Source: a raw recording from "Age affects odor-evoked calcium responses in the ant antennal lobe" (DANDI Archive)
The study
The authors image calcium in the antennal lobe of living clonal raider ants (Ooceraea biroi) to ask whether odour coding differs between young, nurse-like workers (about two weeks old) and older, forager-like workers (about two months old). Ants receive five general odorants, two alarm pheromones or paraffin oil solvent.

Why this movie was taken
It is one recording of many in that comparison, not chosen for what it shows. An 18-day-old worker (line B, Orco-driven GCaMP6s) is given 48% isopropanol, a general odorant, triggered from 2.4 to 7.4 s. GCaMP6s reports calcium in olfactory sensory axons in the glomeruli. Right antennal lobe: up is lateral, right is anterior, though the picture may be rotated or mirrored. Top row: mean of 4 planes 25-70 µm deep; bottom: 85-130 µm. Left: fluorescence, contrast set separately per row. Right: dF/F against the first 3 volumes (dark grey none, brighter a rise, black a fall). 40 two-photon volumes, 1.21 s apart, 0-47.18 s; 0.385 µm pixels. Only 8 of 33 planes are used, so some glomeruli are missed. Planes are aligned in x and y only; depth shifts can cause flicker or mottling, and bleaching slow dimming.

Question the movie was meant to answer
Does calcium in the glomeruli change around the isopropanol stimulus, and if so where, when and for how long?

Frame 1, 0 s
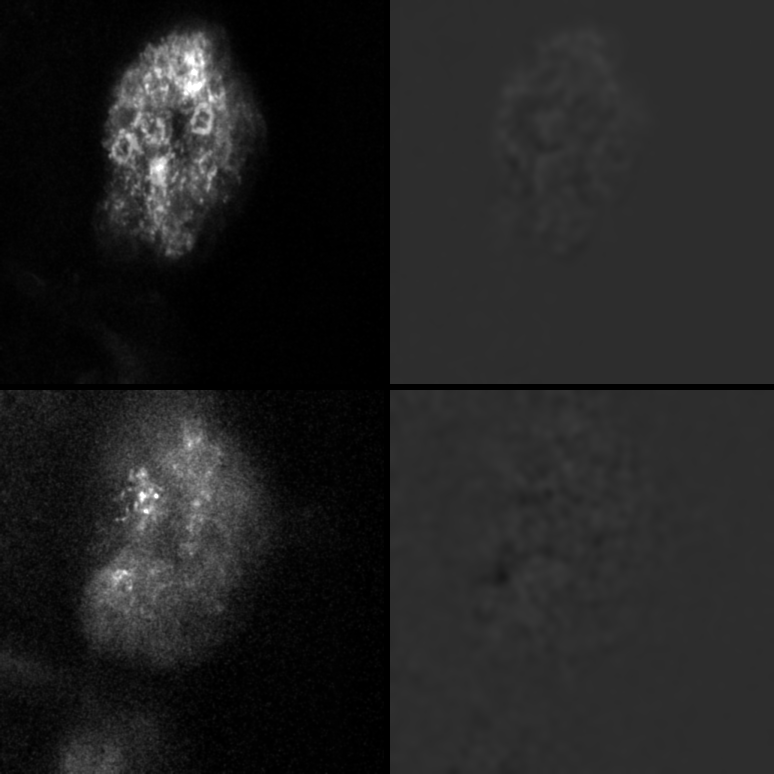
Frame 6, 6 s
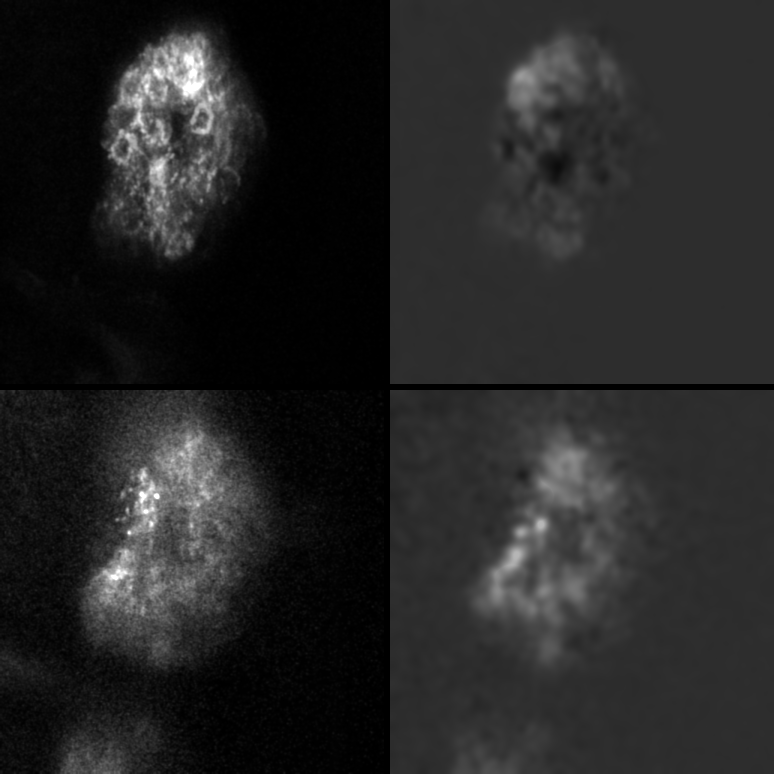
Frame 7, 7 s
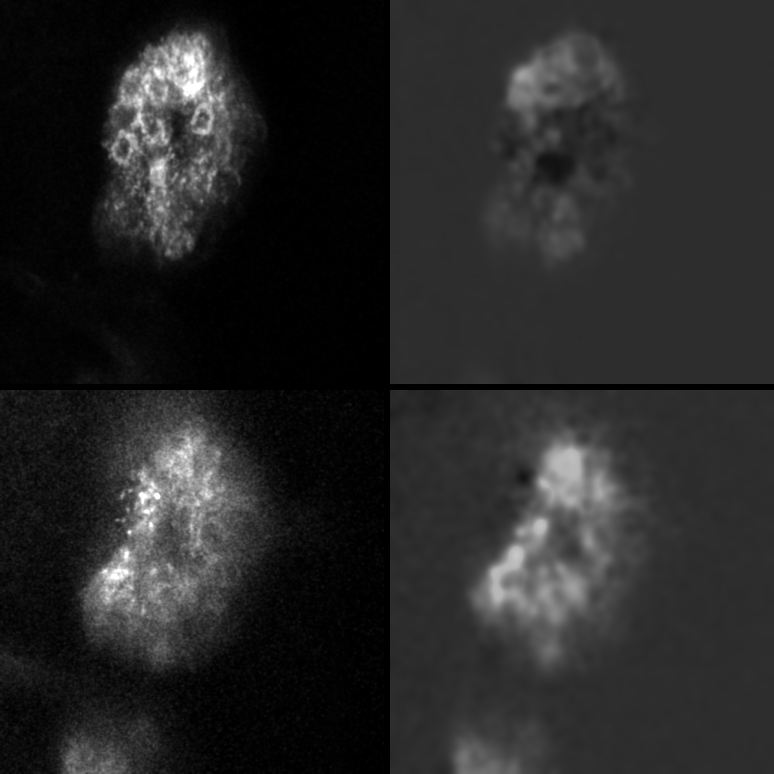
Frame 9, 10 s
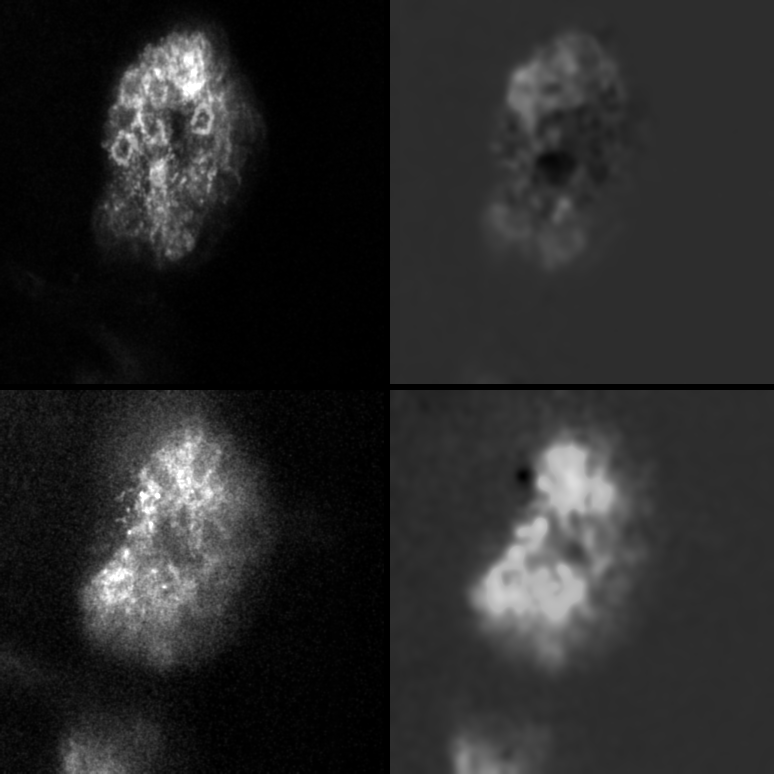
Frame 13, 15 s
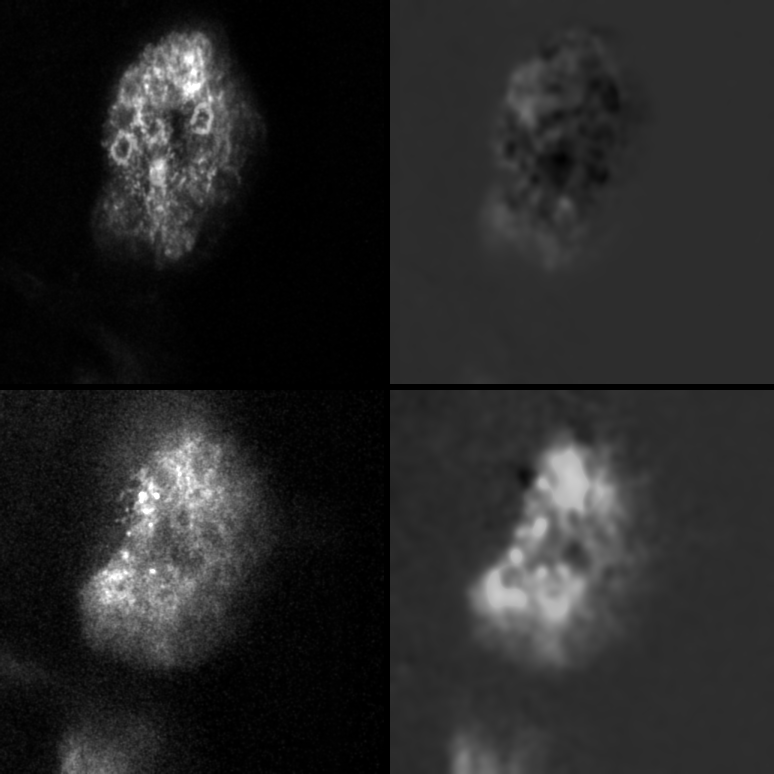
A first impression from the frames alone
A single shallow terminal cluster loses fluorescence as its neighbours gain calcium signal. Seen: the cluster starts to darken at about 5 s, in the same volume as the first shallow lateral rise, and forms a compact dip of about 15-18% by 6-10 s while lateral and medial terminals are above baseline. This comes before bleaching is large, and the dip is much sharper than the later broad deficit. The notes say the early drop recurs in this ant's other isopropanol recording but not with alarm pheromone. Known: fly sensory terminals receive presynaptic GABAergic inhibition, and some insect receptors are inhibited by odours below their spontaneous rate. Inference: the cluster may have high resting calcium that isopropanol suppresses, either at the receptor or by lateral inhibition from the responding glomeruli. A stimulus-locked depth shift could also dim such a bright structure.

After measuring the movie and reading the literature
One smell input dims while its neighbours brighten
When one young ant smelled strong isopropanol, a small bright spot in the middle of its smell centre lost about 7% more calcium-sensor light than in an alarm-scent trial, in 2 of 2 isopropanol trials; a clear loss was not shown in 2 other ants, and slight tissue movement could still be the cause.

The tests that would decide the cause could not be run: all 33 raw planes, solvent trials and a calcium-independent channel. What follows is a confirmed observation with an open cause.

Strong isopropanol excites much of the antennal lobe of young clonal raider ants. In this ant one central shallow spot goes the other way, in 2 of 2 isopropanol trials and 0 of 1 alarm-pheromone trial. Of 26 bright spots, it is the only one more than 3 points below the alarm trial in both. The dip straddles the edge of the brightest terminals and includes dimmer neuropil.

The real size is modest. The cluster falls 11.9% and 13.1% with isopropanol and 5.4% with alarm pheromone, which leaves 6.6 +/- 1.5 and 7.7 +/- 1.7 points. The strong visual contrast also owes much to the rising surround.

Is it calcium? In favour, in-plane shifts are at most half a pixel, and templates of slow drift and between-recording differences, fitted elsewhere in the lobe, predict no loss at the cluster and at most 4 of 17 points over the wider dip. Several measurements go the other way. The excess is already 4-6 points at frame 4, one volume before the shallow rise. It never returns cleanly to zero. The patch loses a little more structure than with alarm pheromone (0.975 against 0.992). Movement-like patterns correlate with the dip box in both isopropanol trials, and one neighbouring ring also loses gain in the second trial. The object is very bright and lies beside a dark gap, and averaging four of the planes could hide light that moved in depth. I put a real fall in axonal calcium at about 45% and depth motion at about 35%.

A look-alike cluster is visible in 3 of 3 other ants. In 2 of 2 isopropanol ants it does not rise (-8% and -4%) while its surround does; in 1 propionic acid ant it stays level. This suggests a non-responder but does not show inhibition, and homology is inferred from place and look. A clear loss is thus counted in 1 of 3 isopropanol ants.

Mechanism is untested. The nearest opened paper, PMC5676773, shows odours inhibiting fly sensory neurons with matching GCaMP falls in glomeruli; PMC5960692 reports negative responses to acids. The source paper reports a very small negative response to propionic acid in two glomeruli, but the passages read describe none to isopropanol. What is left as new is one candidate site in one ant.

The next step is to extract this site in all 33 public planes for solvent and every odour: equal gain in a neighbouring plane would end the biological reading.

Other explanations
(1) Isopropanol-linked depth shift or deformation (about 35%). For: very bright object beside a dark gap; the excess at frame 4; loss of contrast with a small offset gain (gain 0.87, offset +0.04); the box correlations with movement patterns; other ants' movies move. Against: templates under-predict the loss although they explain 34-36% of fine pattern in quiet lobe; ring glomeruli keep their gain at frames 6-7 here (1.02, 0.98). In the second trial one ring falls to 0.95, and 0.91 by frames 8-11; the same ring is also 0.88-0.89 with alarm pheromone, so the ring check is not clean. 
(2) Ordinary fading that differs between trials and is exposed by rising surroundings (about 15%). For: it accounts for somewhat under half of the cluster's fall; late traces also differ by 3-5 points; other ants could be wholly this. Against: excess of 6.6 and 7.7 points at frames 6-10 exceeds noise. 
(3) Non-calcium change such as pH (about 5%): no channel to test it. Against: local. 
(4) Noise, saturation or display scaling (<1%): seen in linearised intensity and in 2 of 2 trials.

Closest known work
Nearest: PMC5676773 (opened): fly sensory neurons are inhibited below basal firing by some odours, confirmed as a GCaMP6m decrease in glomeruli; differs in species, and there the receptor is known and spikes were recorded. PMC11265976 (opened): same ants and sensor; very small negative deflection to propionic acid in G2 and G3; differs in odour and glomeruli. PMC5960692 (opened): negative calcium responses in some fly glomeruli to acetic and propanoic acid; differs in species and odour. PMC13733831 (opened; short extract, no match): spontaneous activity in developing ant sensory neurons. PMC2824883 and PMC10334690: not in the open collection. What is left as new: a candidate isopropanol-linked fall at one central shallow site in one ant.

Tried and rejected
Rejected as full causes: saturation; in-plane drift; late movement modes (0.3-2.3 of 14 points); slow drift and between-recording differences; fading (alarm trial 5.4 of about 12-13 points). 
Rejected as evidence: the deep gain at the same position (about +60% here, at most +8% in the second trial), because it is itself an odour response; the deepest dip in other2, which lies at a gap edge, is already low at frame 3 and has an unsteady baseline; a homologous absolute loss in other ants. 
Could the way the movie was made produce it? The raw display, dF/F smoothing and damping could not: linearised intensity shows it. Averaging 4 planes 15 um apart out of 33 could: signal moved into an unshown plane would look lost. The 3-volume baseline adds error of about 1.5 points, included above.

